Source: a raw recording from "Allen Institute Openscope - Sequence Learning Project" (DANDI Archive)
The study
Head-fixed mice on a running wheel passively watch three 2 s natural movie clips (A, B, C: greyscale close-ups of mice and their surroundings). Four visual cortical areas are imaged at two depths each, before, during and after training on the fixed order A-B-C, to ask whether neurons come to predict a learned sequence and whether this is common to several areas.

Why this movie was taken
It is one recording of many, not chosen for what it shows, and may be uneventful. It covers A-B-C repeats 367-377 of 500, 37 min into a session with four earlier training sessions on record. Awake female mouse 703102 (143 days old, Cux2-CreERT2;Camk2a-tTA;Ai93) expresses GCaMP6f in upper-layer excitatory neurons, brighter when a cell fires. Two-photon, single plane, anteromedial visual cortex (AM), 265 µm deep. Left: fluorescence. Right: dF/F against each pixel's median in this clip, 0% (black) to +49% (white), so steady activity is hidden. Flickering speckle is noise. 142 frames, about 0.42 s apart (four raw frames averaged), 59.32 s; 1.21 µm per pixel. A starts at -1.2 s, B at 0.8, C at 2.8, then repeating every 6 s without gaps. Recorded running speed is 0 throughout. Motion-corrected, cropped, smoothed; possibly rotated or mirrored.

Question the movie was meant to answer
Which cells, if any, change brightness, when, and is their activity related to particular clips or repeats of the sequence?

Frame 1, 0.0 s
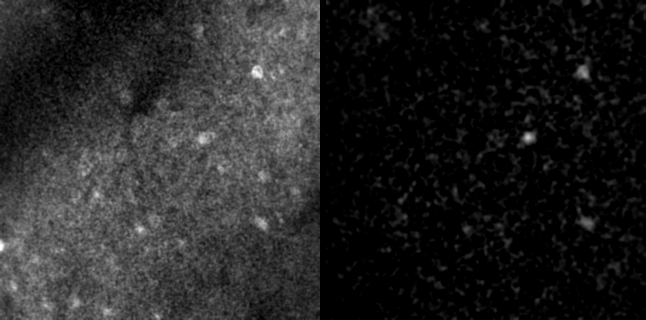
The tissue is layer 2/3 of area AM, a higher visual area, where excitatory pyramidal neurons receive visual input from other cortical areas and the thalamus along with local recurrent input. When one of these cells spikes, calcium enters through voltage-gated channels and binds GCaMP6f. Fluorescence then rises within tens to hundreds of milliseconds and decays over several hundred, so each 0.42 s frame reports recent bursts rather than single spikes. The haze between somata is mostly calcium signal from dendrites and axons, and the broad dark band is probably the shadow of an overlying blood vessel. The experiment asks whether some neurons respond at a fixed phase of the familiar A-B-C cycle, and whether training has made responses anticipate the next clip.

The mouse is stationary and 1.2 s into clip A. Activity is sparse: only three somata stand clearly above their own medians, one central and two nearer the vessel-free side, with the central cell strongest. The brightest of them in raw fluorescence is a ring, as expected when GCaMP stays out of the nucleus. Several other bright somata show no dF/F, so they are near their usual level, which may reflect steady firing or high indicator content. One frame cannot tie the three active cells to A; repeats at 6 s intervals can.

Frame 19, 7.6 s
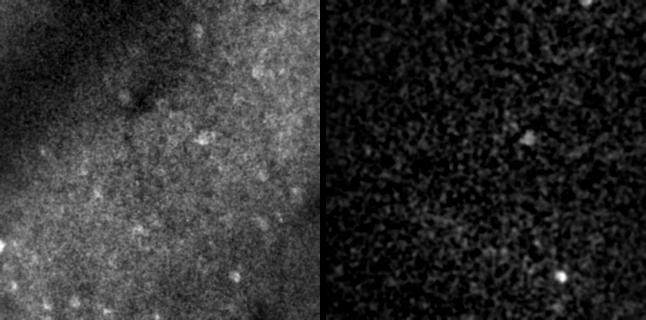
Different neurons take turns firing briefly, so AM's activity is sparse and quickly changing, but some of it already recurs with the clips. The central cell of the first A falls quiet in B, then fires moderately again 0.7 s into the next A, with a fainter neighbour farther from the vessel, so it is a candidate A cell. It is also briefly active 0.8 s into the second B, so not exclusively. Its two first-frame companions peak late in the first A and do not return in the next.

Late in the first B, two neighbours at the tissue edge light up together and stay bright into C onset, when another edge cell takes over. The strongest event comes 1 s into C. A cell beside the vessel shadow, moderately active in B, saturates the dF/F scale, and calcium rises in two thin processes, probably dendrites invaded by backpropagating spikes. Its signal is gone 0.7 s into A.

A cell far from the vessel now fires strongly 0.8 s into B, having been moderately active 0.9 s into the first B. The haze between somata also brightens by about 3%, after a smaller rise 0.5 s into the first B. Both hint that B drives AM, through a few somata and through many dendrites and axons.

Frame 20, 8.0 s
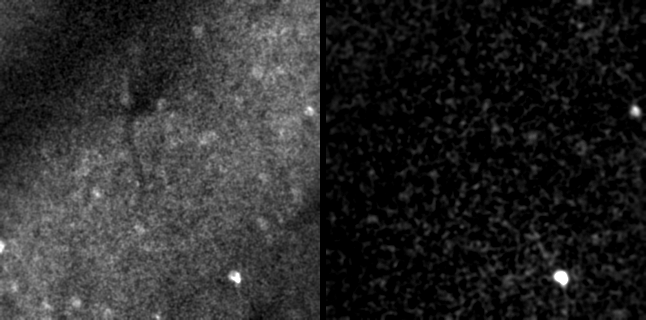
The strongly firing cell far from the vessel keeps spiking through mid-B. Its soma now saturates the dF/F scale, where 0.4 s earlier it was smaller and dimmer, so calcium is still being added faster than it is cleared. A faint streak has also appeared along a process leading from the soma toward the tissue centre, as expected if the burst backpropagates into a dendrite, though it barely exceeds the noise. This is the second B in which this cell has been active.

A second soma, at the tissue edge, goes from weak to bright within one frame, 1.2 s into B, while the central cell falls to about a third of its signal, as expected when calcium clears and GCaMP6f decays after a short burst. The haze between somata is already sinking back toward its usual level, so the brightening of the neuropil was brief. The edge cell was not active in the first B, so whether it prefers B needs the next repeat.

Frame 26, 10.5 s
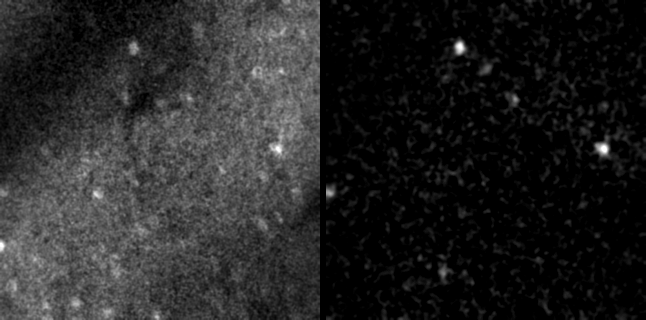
The active set in AM changes as B gives way to C. The strong B cell stays saturated until C begins, then falls steeply to almost its median by 0.9 s into C. Its spiking therefore probably stopped around the end of B, and the signal seen early in C is mostly residual calcium being cleared. The edge cell faded sooner, within about 0.8 s, which fits a shorter burst.

New cells are recruited gradually during C. A soma near the vessel shadow brightens faintly first, then its neighbour within the shadow climbs over three frames and is strong by 1.7 s. A cell on the vessel-free side rises over the last two frames, with weaker signals elsewhere. This staggered onset favours separate spiking over a shared movement.

At the phase of the previous C's saturating burst, no cell saturates, so that response did not repeat with the same strength and timing. The late risers could be responding to C or anticipating A; one pass cannot separate these.

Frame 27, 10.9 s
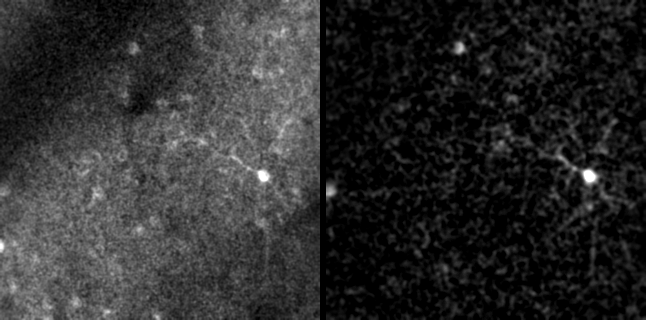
As C ends and A begins, a pyramidal cell far from the vessel saturates the dF/F scale, and calcium signal now outlines part of its dendritic tree. One branch runs from the soma toward the tissue centre for many soma widths, and fainter segments radiate in other directions. Signal in soma and dendrites together fits a strong burst backpropagating into the arbor. The frame is centred only about 0.1 s into A, so the spiking probably began in late C or at the transition, too early for much response to A.

The late-C cell nearby is a separate soma, and it drops to about a quarter of its signal within one frame. That is a steep fall but not impossible if its burst ended early in the frame interval, and the vessel-shadow cell fades more slowly. Steadily bright somata keep their contrast, so a change of depth is not needed to explain the far cell's onset. The haze between somata also brightens by about 2%, as it did by about 1% early in the previous A, so diffuse dendritic and axonal activity may accompany the switch to A.

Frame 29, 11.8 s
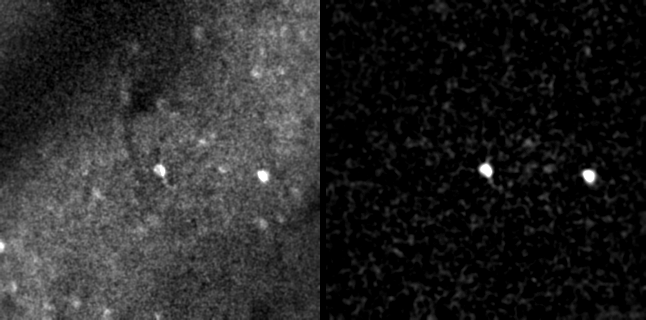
A second pyramidal cell, near the tissue centre, becomes strongly active during A. Its soma goes from undetectable to saturated within one frame, by 1.0 s into A, with a faint stub of process that probably reflects a burst invading its proximal dendrite. It is not the central cell of the first A, which lies about 60 µm away, so it adds no repeat to that cell's record. That earlier cell and its neighbour show only weak signal 0.6 s into A, and the far cell's dendrite passes close enough to account for part of it.

The far cell stays saturated, and its soma looks largest 0.5 s into A, so its spiking continues into A. Its main dendrite is still lit then, and loses most of its signal by 1.0 s while the soma stays bright. Thin dendrites clear calcium faster than somata, so the strongest part of the burst has probably passed. The vessel-shadow cell has returned to its median.

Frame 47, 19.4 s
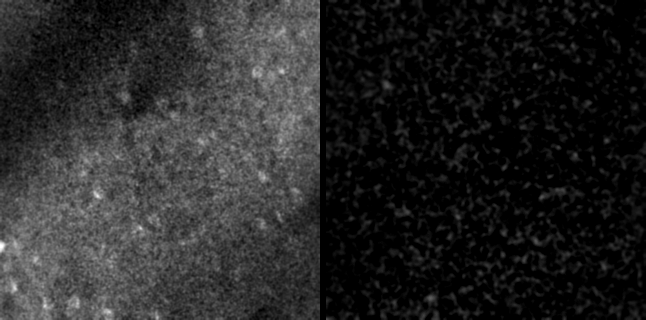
AM falls back to very sparse firing, but several cells return with the clips that drove them before. The far cell fades during A, while the second A cell dims and then brightens again 0.2 s into B, so it probably fired another burst across the boundary; both are near their medians by 1.5 s into B.

From 0.6 s into B, the edge cell that fired at 8.0 s becomes active, saturates at 1.1 s and fades through the rest of the clip. The strong B cell of the previous pass also fires, at 1.1 s, more weakly and briefly. The first has now fired in two successive Bs and the second in three, which makes both good candidates for B responses. A soma near the vessel shadow fires from late B into C, when the far cell recovers moderately.

The central cell of the first A fires moderately 0.4-0.9 s into the next A, the phase at which it fired at 5.4 s, so its link to A gains support. Neither of the two strong A cells of the last pass repeats. By 0.6 s into B, no soma stands out, so even the B candidates do not fire early in the clip.

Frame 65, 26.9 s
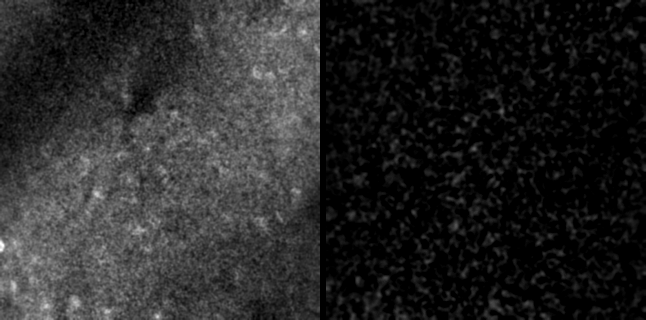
AM stays sparse, with near-silent moments, yet the same few neurons keep returning at similar points in the sequence. The cell with the strong burst at 8.0 s fires again mid-B, for the fourth B in a row. Late in this B, an edge soma saturates and a short adjoining process brightens, probably as the burst invades a proximal dendrite; one of the edge pair that fired late in the first B lies at the same place. A weaker cell by the vessel shadow is active too, and both are near their medians by mid-C.

Early in A, the central cell of the first A is again moderately active at 0.3-0.8 s, together with a vessel-shadow cell and a third soma. By 1.0-1.6 s others replace them, including a cell close to the central soma and a saturated one at the tissue edge. Such separate timing excludes a shared field-wide brightening.

In the next B, the edge cell of 8.0 s and 13.8 s fires strongly at 0.9-1.3 s, its third B of four. It is distinct from the late-B edge cell, and neither is active at C onset. B therefore seems to recruit different neurons in its middle and at its end, though none does so on every pass.

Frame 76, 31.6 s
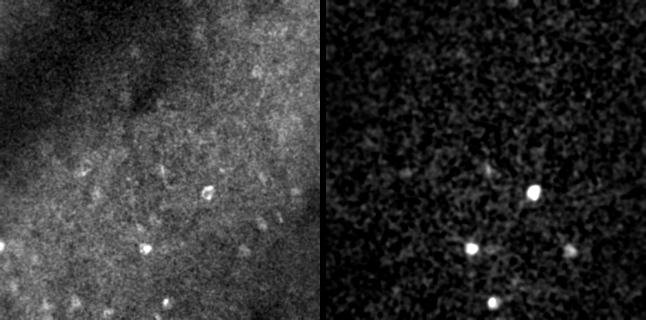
AM stays almost silent through most of C, apart from a brief edge cell at 0.5 s, then separate bursts recruit different pyramidal cells in A and early B. By 0.6 s into A, two neighbouring central somata are active. The one nearer the vessel is the cell already active in most earlier A clips; it remains bright at 1.1 s while its neighbour fades, so their bursts probably ended at different times. Both had been inactive at A onset, which gives no sign of anticipation. A third cell between them then takes over, and a cell far from the vessel fires from 1.5 s.

That far cell persists 0.8 s into B, when three others saturate, including one with the nucleus-sparing ring of a pyramidal soma. Strong activity from these cells has not been seen in earlier Bs, so they are not reliably B-locked.

The haze between somata brightens by about 3% at the same moment. It has risen within the first second or so of every B so far, so it probably reports visually driven calcium in many dendrites and axons. In mouse V1, such neuropil responses are more reliable than those of nearby cells (PMC5519560), as seems true here in AM.

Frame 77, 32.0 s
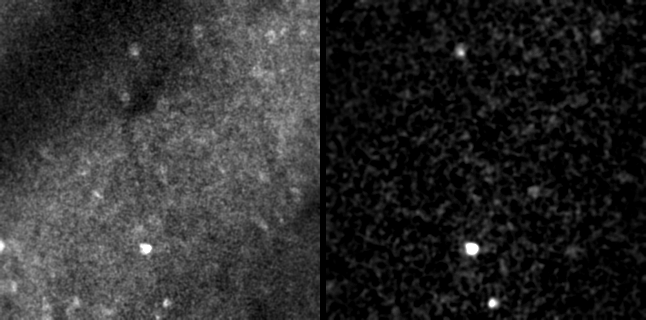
The group of neurons active in early B splits by 1.2 s into the clip. Two cells stay strongly active: one soma stays saturated and looks slightly larger and more evenly filled, so it is probably still spiking, while the edge cell stays bright but shrinks a little, as if its burst is ending.

The ring-shaped pyramidal cell falls to about a fifth of its signal in one frame, and the far cell fades nearly to its median. The ring cell's loss is steeper than that of most bursts here, though a brief burst ending early in the interval, followed by calcium clearance and GCaMP6f decay, could produce it. Steadily bright somata do not change together, so nothing else points to a depth shift.

A vessel-shadow soma becomes moderately active, probably through new spiking. The edge cell of this B is a different neuron from the one that fired at this phase at 8.0 s. That cell and the other earlier B cell are both quiet here, so their responses to B fail on some passes. The haze between somata remains raised, so the diffuse drive from B is present even when those somata do not fire.

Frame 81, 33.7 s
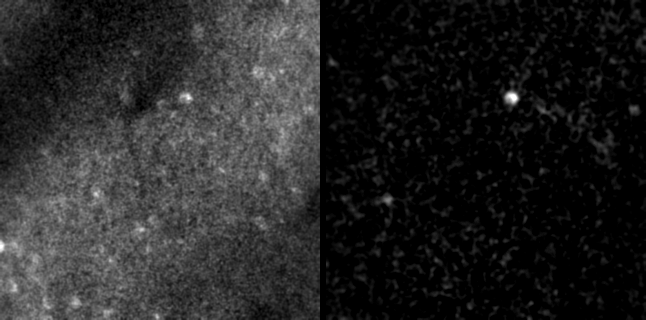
AM's active set turns over again from B into C. The saturated pyramidal cell dims stepwise from 1.2 s into B, is faint at the B-C boundary and then reaches its median, so its strong spiking had probably ended by late B, leaving residual calcium to clear. The edge cell beyond it drops out within one frame. Another cell, on the opposite side at the tissue edge, is bright only from late B to C onset. It matches one of the edge pair that fired at this phase of the first B, which adds to the signs that late B recruits a group of cells there.

A soma beside the vessel shadow is weakly active from late B, then fires strongly 0.9 s into C. A faint, patchy streak runs away from it, possibly a dendrite invaded by backpropagating spikes. Its timing resembles the strong event 1 s into the first C, but it lies about 150 µm from that cell and is a different neuron. Neither repeats at this phase of the other Cs so far, so no C response is established.

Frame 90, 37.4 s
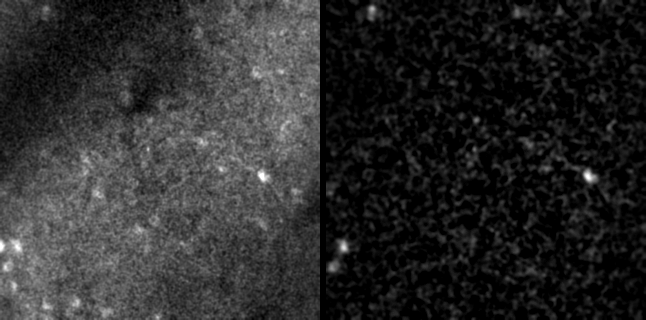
AM passes activity from a cell firing across the C-to-A boundary to a central pair in A, then to other neurons in early B. The soma beside the vessel shadow stays bright from mid-C until 0.5 s into A and is gone by 1.4 s. It dims slightly late in C and brightens again at A onset, outlasting typical GCaMP6f decay after one burst, so it probably kept spiking.

By 0.5 s into A, the same two central somata as in the previous A are active. The one farther from the vessel saturates and lasts to 1.4 s, while the vessel-side cell is weaker and briefer this time. The vessel-side cell has now fired in nearly every A, always within the clip and not before it, which favours a visual response to A of variable strength.

Two edge somata then saturate and start fading, while a cell far from the vessel fires 0.6 s into B, with a faint process toward the tissue centre. It is the dendrite-bearing cell that fired across C and A at 10.9-11.8 s, not the early-B cell of 7.6 s, so this burst does not repeat a B response. The haze between somata has risen again, as in each earlier B.

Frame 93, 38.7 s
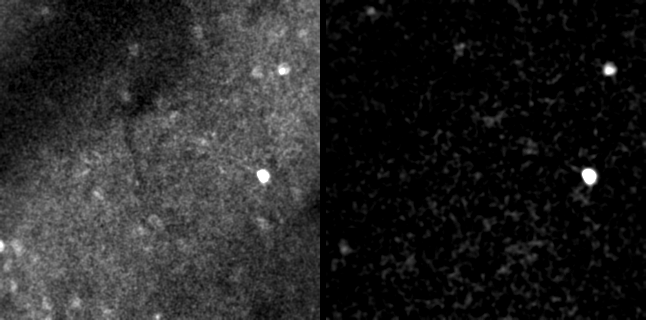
One pyramidal cell far from the vessel dominates AM's activity through the second half of B. Its soma goes from strong to saturated by 1.1 s into the clip and stays so until just before C, so calcium probably keeps entering through a sustained burst. A long dendrite toward the tissue centre and fainter processes light up with it, confirming that the 37.4 s streak was its dendrite and fitting backpropagating spikes. It is the same cell that lit its dendrites at the C-to-A transition at 10.9 s, so it is not specific to B.

By 1.5 s the near part of the dendrite dims while a more distant stretch is visible, and by 1.9 s most dendritic signal is gone although the soma is still saturated. Thin dendrites clear calcium quickly, so the strongest spiking was probably around 1.1 s and weaker firing has followed.

A second, separate soma fires strongly from 1.5 s, while the earlier edge cells fade. The strong B cell of the first four passes is only weakly active at 1.1 s, when the haze between somata peaks. The B input therefore still arrives, but recruits a different set of somata.

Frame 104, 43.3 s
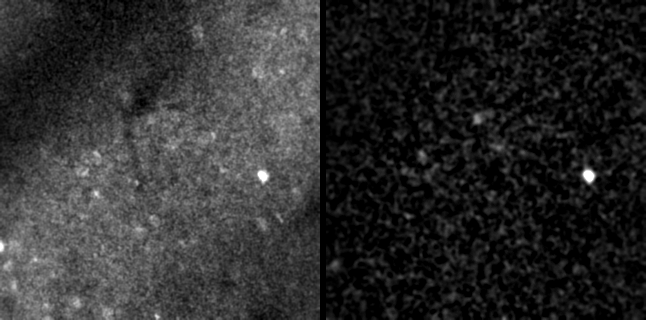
One pyramidal cell far from the vessel now fires across the clip boundaries. The soma that dominated late B stays saturated through all of C and A and 0.5 s into the next B, over 5 s in all, much longer than GCaMP6f decay after one burst, so repeated spiking probably sustains its calcium. Its bright patch shrinks in C and enlarges at A onset and 1.3 s into A. Its main dendrite lights up again at exactly those two moments, so these were probably renewed strong bursts that backpropagated. Such persistence argues against tuning to B alone.

Other neurons still fire briefly. The second late-B cell fades during C, and a vessel-shadow soma is active only late in C. By 0.4 s into A, the vessel-side member of the central pair fires strongly and stays bright to 0.9 s, then fades by 1.7 s. Its usual partner, farther from the vessel, is only faint this time; the weak second soma is another cell, nearer the vessel. The vessel-side cell was not active at A onset, so it again follows the start of the clip. It is the best candidate for an A response, while its partner joins on only some passes.

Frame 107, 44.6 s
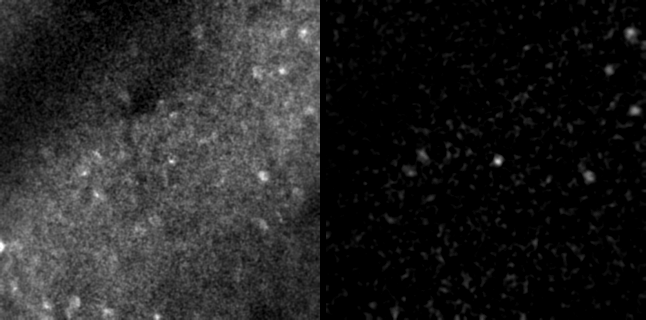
AM's longest-active cell finally stops its sustained firing as a scattered group takes over in mid-B. The far soma, saturated from late in the previous B, dims stepwise after 0.5 s into this clip and is weak by 1.8 s, just before C. This gradual decline fits calcium clearance after spiking has slowed or stopped. It fires in the second half of one B but fades there in the next, further evidence against B locking.

By 1.0 s into B, a central soma, an edge soma and a weaker one across the thin vessel have all lit up within one frame. Their wide separation favours near-coincident bursts. The edge cell is the one that fired at 8.0, 13.8 and 25.5 s, at much the same point in B, so it has now fired in four of the eight Bs and shows only weak signal at other times. The weaker soma across the vessel is the cell of the strong burst in the first C. The edge cell saturates for two frames, then drops sharply, while the central cell fades more slowly.

By 1.8 s, two more edge-side somata are moderate. One is the late-B edge cell of 2.5 and 20.2 s, so the end of B has recruited it again.

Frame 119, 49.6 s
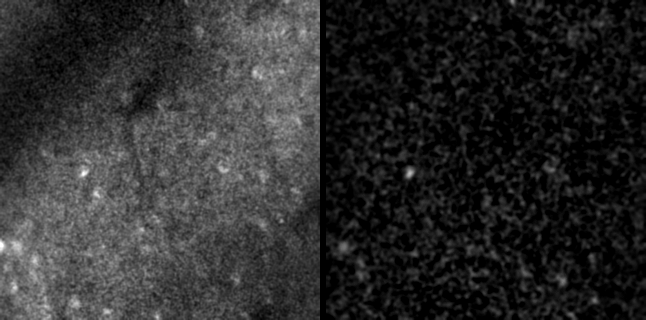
AM's pair of central somata in this A is not the usual one, so firing near the centre mixes several neurons. The B-active cells have mostly faded by 0.6 s into C, when a soma at the opposite tissue edge is moderately active. By 1.5 s, another cell lights up beside the far soma, which is itself only faint; that cell also fired late in the C at 10.5 s.

Neither central cell stands out then. By 0.3 s into A the pair's member farther from the vessel is active; it saturates at 0.7 s and declines by 1.2 s. The second soma is not its usual partner but the cell nearer the vessel that was weakly active in the previous A. The vessel-side member, which fired in most earlier A clips, stays close to its median. The pair therefore responds to A unreliably cell by cell, and either member can miss a repeat.

Late in A an edge cell fires, as it did late in the A before 24.6 s. By 0.8 s into B, a soma near the vessel shadow is moderately active; it is the cell that was weakly active in the previous B. The haze between somata has risen strongly, as in each B.

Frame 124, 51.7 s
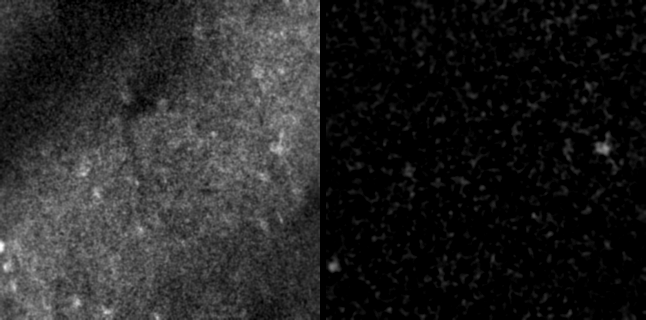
AM moves from a local pair late in B to single, widely separated cells in C. The soma near the vessel shadow weakens through B, probably as its calcium clears, while an adjacent pyramidal cell appears as a moderate, nucleus-sparing ring 1.7 s into the clip. This ring cell also fired from late B into C around 14.6 s. The late-B edge cell is moderately active with it, so the end of B again recruits cells seen there before. All are near their medians 0.1 s into C, as expected after short, weak bursts.

The field is then almost silent until an edge soma saturates 0.5 s into C and falls to a moderate signal by 0.9 s, as expected after a short burst. By then a soma on the other side of the thin vessel is firing. Both lie where cells fired in the previous C, in the same order, the edge cell first and the other later. The second also fired in two earlier Cs, which makes it a tentative C candidate. No strong burst beside the vessel shadow occurs at 0.9 s, so the cell that fired there at 33.7 s shows no consistent C response.

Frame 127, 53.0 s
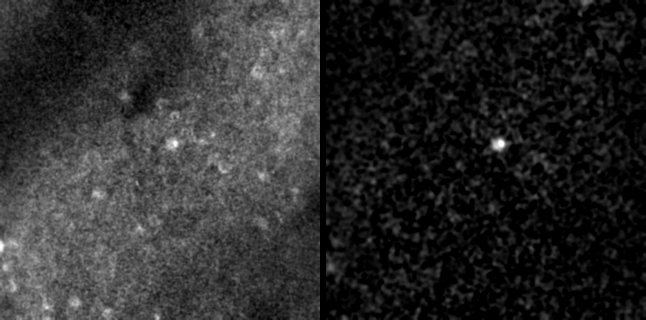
AM falls almost silent late in C, then one central neuron fires strongly as A begins. Both C-active cells fade over about 0.8 s, as expected when calcium clears after short bursts, and no soma stands out 1.8 s into C. By 0.2 s into A, the central soma saturates the dF/F scale and is bright in raw fluorescence, so it probably fired a burst around the transition.

This cell belongs to neither member of the pair that fired in A at 29.4 and 35.3 s, both of which are quiet. It is the neighbour nearer the vessel that was weakly active early in the last two A clips, so this is its third successive A. The quiet late-C frame offers no sign of anticipation in this pass and favours a rapid response to A. However, each frame averages 0.4 s, so a burst just before the switch cannot be excluded.

The haze between somata rises by about 2% at the same time. It has often risen at A onset, though less reliably than early in B, so it probably reflects diffuse input reaching many dendrites and axons as the clip changes.

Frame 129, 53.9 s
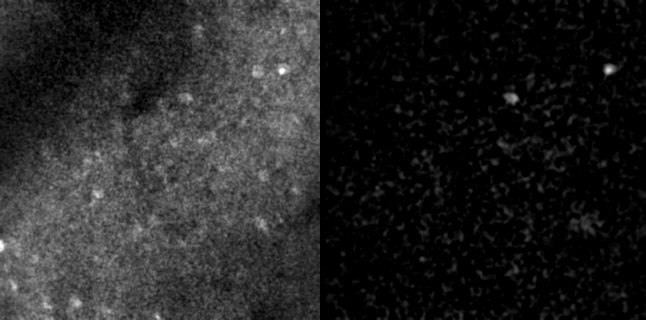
AM hands activity from the central neuron to two other, widely separated cells as A proceeds. The central soma falls to about a third of its signal by 0.6 s into A and reaches its median by 1.1 s. This pace fits calcium clearance and GCaMP6f decay after a short burst, so it probably stopped spiking soon after the start of A. The haze between somata subsides over the same time, so the diffuse activity at A onset was brief too.

By 1.1 s into A, a soma on the vessel side of centre is moderately active, and a more distant one far from the vessel fires more strongly and stands out in raw fluorescence. The first is the cell that fired from mid-C into A around 34 s, and the second the late-B cell of 38.7 s, so neither is tied to A.

In several earlier passes the usual central pair was active around this phase. Neither member is clear at any time in this A. Their response to A is therefore unreliable, and a neighbouring cell can respond when they do not.

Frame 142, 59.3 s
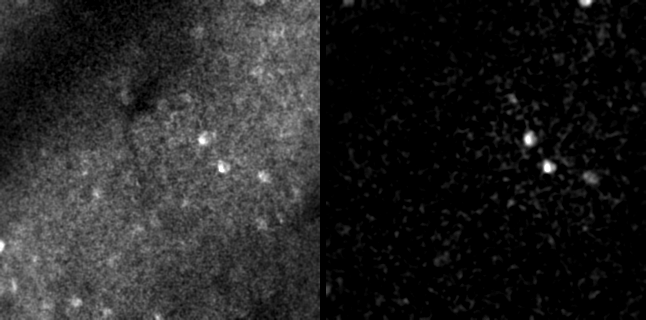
AM fires sparsely through B and C, then reactivates its central pair with the next A. At 0.3 s into B, an edge neuron fires and calcium outlines several of its dendrites for one frame, as expected when a burst backpropagates; its soma stays weakly active through the clip. From 1.2 s, a neuron near the vessel shadow is moderately active and weakens by 0.8 s into C, probably as calcium clears. It is not one of the two cells active there in the previous B. In C, an edge soma saturates and a vessel-shadow cell is moderate, but only traces remain at 1.7 s. The edge cell of the two previous Cs is only weak, so its link to C weakens.

Neither central cell is active 0.1 s into A. By 0.5 s, both are saturated and bright in raw fluorescence, with a weak far cell and a strong edge cell that has fired early in several A clips. Little field-wide dF/F accompanies them. The vessel-side member has now fired in eight of eleven A clips and otherwise clearly only once, early in a B. A sensory response to A, beginning within about half a second, is the best-supported relation in this recording.

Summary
In layer 2/3 of AM, excitatory neurons convert visual, recurrent and internal-state input into spikes. Spiking lets calcium in, and GCaMP6f reports it with a slow decay. Somatic activity was sparse, with brief bursts moving among scattered cells and near-silence between them (19.4 s, C near 28 s, late C before 53.0 s). Many of these bursts came back at the same clip.

The haze of dendrites and axons kept better time than the somata. It brightened early in each of the ten Bs, usually by 2-3%, with smaller rises near A onset and in early C. The strongest somatic bursts also lit dendrites, probably by backpropagation (10.9, 37.9, 40.8, 42.1, 55.1 s). One cell far from the vessel fired at 10.9-12 s, then stayed saturated from 37.9 to 43.3 s across B, C, A and B. Steadily bright somata did not fluctuate together, so the brain probably stayed close to one depth.

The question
Yes, for several cells. The best case is the vessel-side central cell. It fired in eight of eleven A clips (0.0, 5.4, 17.3, 23.1, 29.4, 35.3, 41.2, 59.3 s), mostly first seen 0.3-0.7 s after onset, and otherwise clearly only once, at 7.6 s in B. Its partner farther from the vessel exceeded noise in six A clips, one overlapped by a dendrite, and in no B or C. At 53.0 s a third neighbour fired instead.

B recruited others. One cell fired in the first four Bs (strongest at 8.0 s), an edge cell in four of ten (8.0, 13.8, 25.5, 43.8 s), and another edge cell late in about half. One soma fired late or midway in four Cs. The far cell crossed clip boundaries and was not tuned to one clip.

In a session of the same mouse two days earlier, with clips and grey in random order, the cell matching the vessel-side one by position fired in all nine A clips and in none of the B, C or grey periods. It therefore needs A on the screen, not C before it. The present recording shows no clear anticipation, but fixed order alone cannot test prediction.

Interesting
1. A sparse, repeatable A cell. In another session five days before the random-order one it fired in nine of ten A clips, so its preference seems to last at least a week. Matching across days is by position only. Confidence in the A response is high, in its stability moderate. Test by tracking matched cells over all repeats and sessions, including omitted clips.

2. Neuropil follows the clips more faithfully than somata. In V1, neuropil visual responses are also more reliable than those of neighbouring cells (PMC5519560). The same profile appeared in the random-order session, stronger after clips than after grey, so learned order is not required. It was nearly absent in AM of another, mostly running mouse, which argues against simple leakage of screen light but does not exclude it. Confidence is moderate. Test with shutters, blank fields and labelled long-range axons.

3. The far cell's signal outlasts GCaMP6f decay many times over, and its dendrite lit whenever its soma swelled, so it probably burst repeatedly. Why is unknown; internal state or recurrent input are possible. The abnormal events known from some Ai93 mice cover large regions of cortex and were seen in only one of seven mice of this genotype (PMC5604087), unlike this single cell. Test whether such episodes occur in grey screen and follow pupil or face movement.

